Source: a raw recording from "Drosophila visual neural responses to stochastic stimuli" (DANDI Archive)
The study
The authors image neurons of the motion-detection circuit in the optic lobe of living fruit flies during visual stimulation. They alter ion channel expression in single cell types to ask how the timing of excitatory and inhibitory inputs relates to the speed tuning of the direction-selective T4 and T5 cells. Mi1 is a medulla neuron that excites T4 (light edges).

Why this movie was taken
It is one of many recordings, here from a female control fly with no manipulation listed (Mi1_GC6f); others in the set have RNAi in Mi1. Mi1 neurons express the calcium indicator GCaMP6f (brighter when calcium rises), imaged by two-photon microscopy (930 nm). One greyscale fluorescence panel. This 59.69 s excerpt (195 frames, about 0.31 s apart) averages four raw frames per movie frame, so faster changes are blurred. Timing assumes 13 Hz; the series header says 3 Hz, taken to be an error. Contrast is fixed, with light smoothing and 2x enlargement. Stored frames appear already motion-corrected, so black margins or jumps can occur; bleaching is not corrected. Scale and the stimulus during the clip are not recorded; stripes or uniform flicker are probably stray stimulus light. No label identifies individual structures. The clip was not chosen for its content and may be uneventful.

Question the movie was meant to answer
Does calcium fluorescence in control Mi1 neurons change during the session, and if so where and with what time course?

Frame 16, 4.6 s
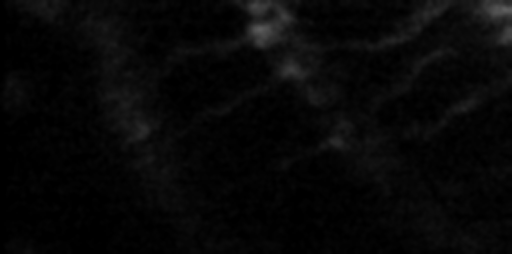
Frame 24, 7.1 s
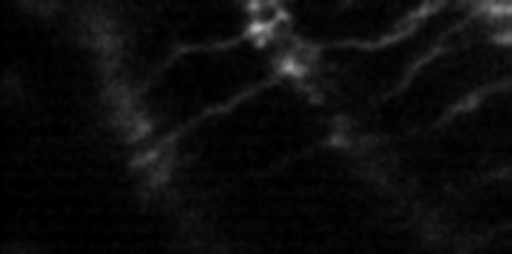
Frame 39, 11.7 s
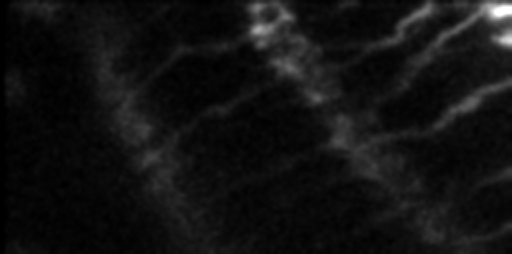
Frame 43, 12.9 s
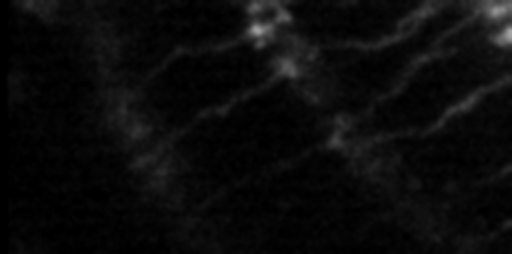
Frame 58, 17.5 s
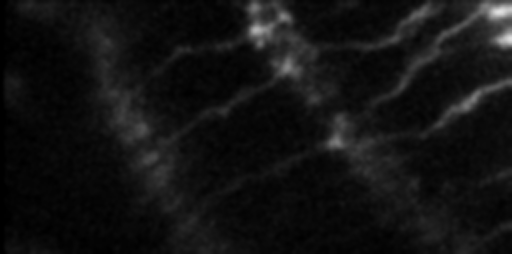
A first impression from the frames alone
Square-like cycle of about 10 s that switches which Mi1 membrane is in focus, so brain movement is probably locked to an external or stimulus clock. Seen: somata fall near 3, 12.6, 23, 33, 43 and 53 s and return near 8, 17.5, 28, 38, 48 and 57.8 s, each time with fast edges and a flat plateau. The same fibres and arbor parts appear and vanish in each state. When somata are dim, connecting processes and terminals are often clearest, so this is not a uniform gain change. Known: 5 s ON and OFF full-field flashes have been used on this circuit (PMC6845231). Inference: the fly moves its head, retina or brain in time with the stimulus, or the stage moves. Movement at the stimulus period would mimic a calcium response and would survive trial averaging, which makes it more harmful than random motion.

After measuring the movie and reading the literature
Ten-second brightness swap follows the visual display
In one fly, two sets of Mi1 nerve-cell parts change their relative brightness about every five seconds, in step with faint stripes that probably come from the visual display, and it is not settled whether this is the cells answering the display or the brain moving slightly in and out of focus.

The cause is not settled: depth was not measured, no red marker or stimulus file exists here, and some measurements favour movement. What follows is seen in one movie of one fly.

The reader saw something real. The picture alternates between two states, with 12 switches in 60 s and a period of 10.04-10.08 s. The mid arbor and one soma separate completely in 6 of 6 bright and 6 of 6 dim epochs. It is less square than claimed, since a sine fits as well. It is not uniform gain, because one fibre is dimmer when the somata are bright.

The external clock, which the reader inferred, is testable in the images. Horizontal stripes in dark pixels cycle at 10.05 s; all six stripe-off times come 0-2 frames before the somata brighten, and all six stripe-on times 1-5 frames before they dim. The stripe clock is clear in 3 of 5 other movies. That the stripes are display light is inferred from a rate near 180 Hz.

I favour stimulus-driven calcium in some cells (55%). Segments of two cells are mostly two to three times brighter in one state, while two other cells stay at 0.62-0.82 and 1.0-1.5. Another fly on the same clock brightens with one sign almost everywhere.

Against this, the bright cells were traced on a difference image, which biases the ratios, and one of their four paths is erratic. On the unbiased mean image, 3 of 3 right-side axons change ratio along their length, while 3 of 3 left-side fibres are nearly level. Merging strands may explain this, but not demonstrably in the third axon. Arbor texture agrees less between states, small sideways offsets exist, and the motion-correction margin is larger in the dim state in 4 of 6 pairs. In rec_15983405 the image-stripe correlation has the opposite sign (+0.42). Movement as main cause gets 25% and a mixture 17%.

Processing: averaging four raw frames blurs edges and limits timing to 0.31 s, but is unlikely to create a 10 s cycle shared by image and stripes. Motion correction may hide lateral movement and cannot correct depth, and a single optical section cannot tell depth from calcium. The clip is one minute of a longer recording, and all times assume 13 Hz.

The nearest paper opened, PMC6845231, already shows Mi1 answering 5 s flashes; PMC7318612 shows the movement form in mice. What is left is the opposite-sign swap in this movie and stripes usable as a stimulus log. The source paper could not be opened; its abstract gives no stimulus timing or motion check.

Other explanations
1. Axial movement or tilt locked to the stimulus (reader's idea), about 25% as main cause. For: opposite-sign changes; 3 of 3 right-side axons with gradients; lower cross-state texture correlation; local x offsets; margin larger in B in 4 of 6 pairs. Against: left-side fibres nearly level, fibre widths little changed; two ratio clusters; no swap in the other strongly cycling fly. Parallel columns could swap as whole sheets, so whole-cell ratios would not exclude it.
2. Calcium plus some stimulus-locked movement, about 17%.
3. Stage, laser, detector or added stray light, about 3%. Against: two sets change differently and stripes are strongest when somata are dimmest.
Separate: fast common-mode flicker (frame-to-frame log SD 0.25 in A, 0.19 in B), cause unknown.

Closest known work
Nearest: PMC6845231 (opened, passages): Mi1 with GCaMP6f shown 5 s full-field flashes rises at ON and decays to a plateau within 2 s. Same cell, indicator and half-period. Left as new: only the opposite-sign swap in this one movie and the use of stripes as a stimulus clock.
PMC7318612 (opened, passages): axial movement of micrometres makes some synapses brighten and others dim, tied to locomotion in mice; same form as rival 1, with depth measured.
PMC10103069 (opened, passages): fly retinal muscles track visual motion and shift receptive fields; possible trigger, no medulla focus shift in the passages read.
PMC8371135 (opened, passages): receptive fields of single Tm9 cells; background only.
PMC12214772 (not opened; abstract): brain motion confounds fluorescence.

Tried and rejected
Dark-patch brightness as stimulus log: no state difference (2.75 vs 2.80); stripe power worked instead. Circular-shift null for stripe power (fraction 0.30) was uninformative, because rolling a periodic signal preserves it; replaced by period fit, off-band control and switch timing. More contrast flicker in the bright state: inconsistent between epochs. Soma slower than neurite as proof of calcium: fitted intervals overlap. Gradients along fibres: not decisive, but they count against the favoured reading. Texture correlation: no pure-focus positive control. Whole-frame registration gave only -0.15, 0.05 px between states, which is uninformative after motion correction.

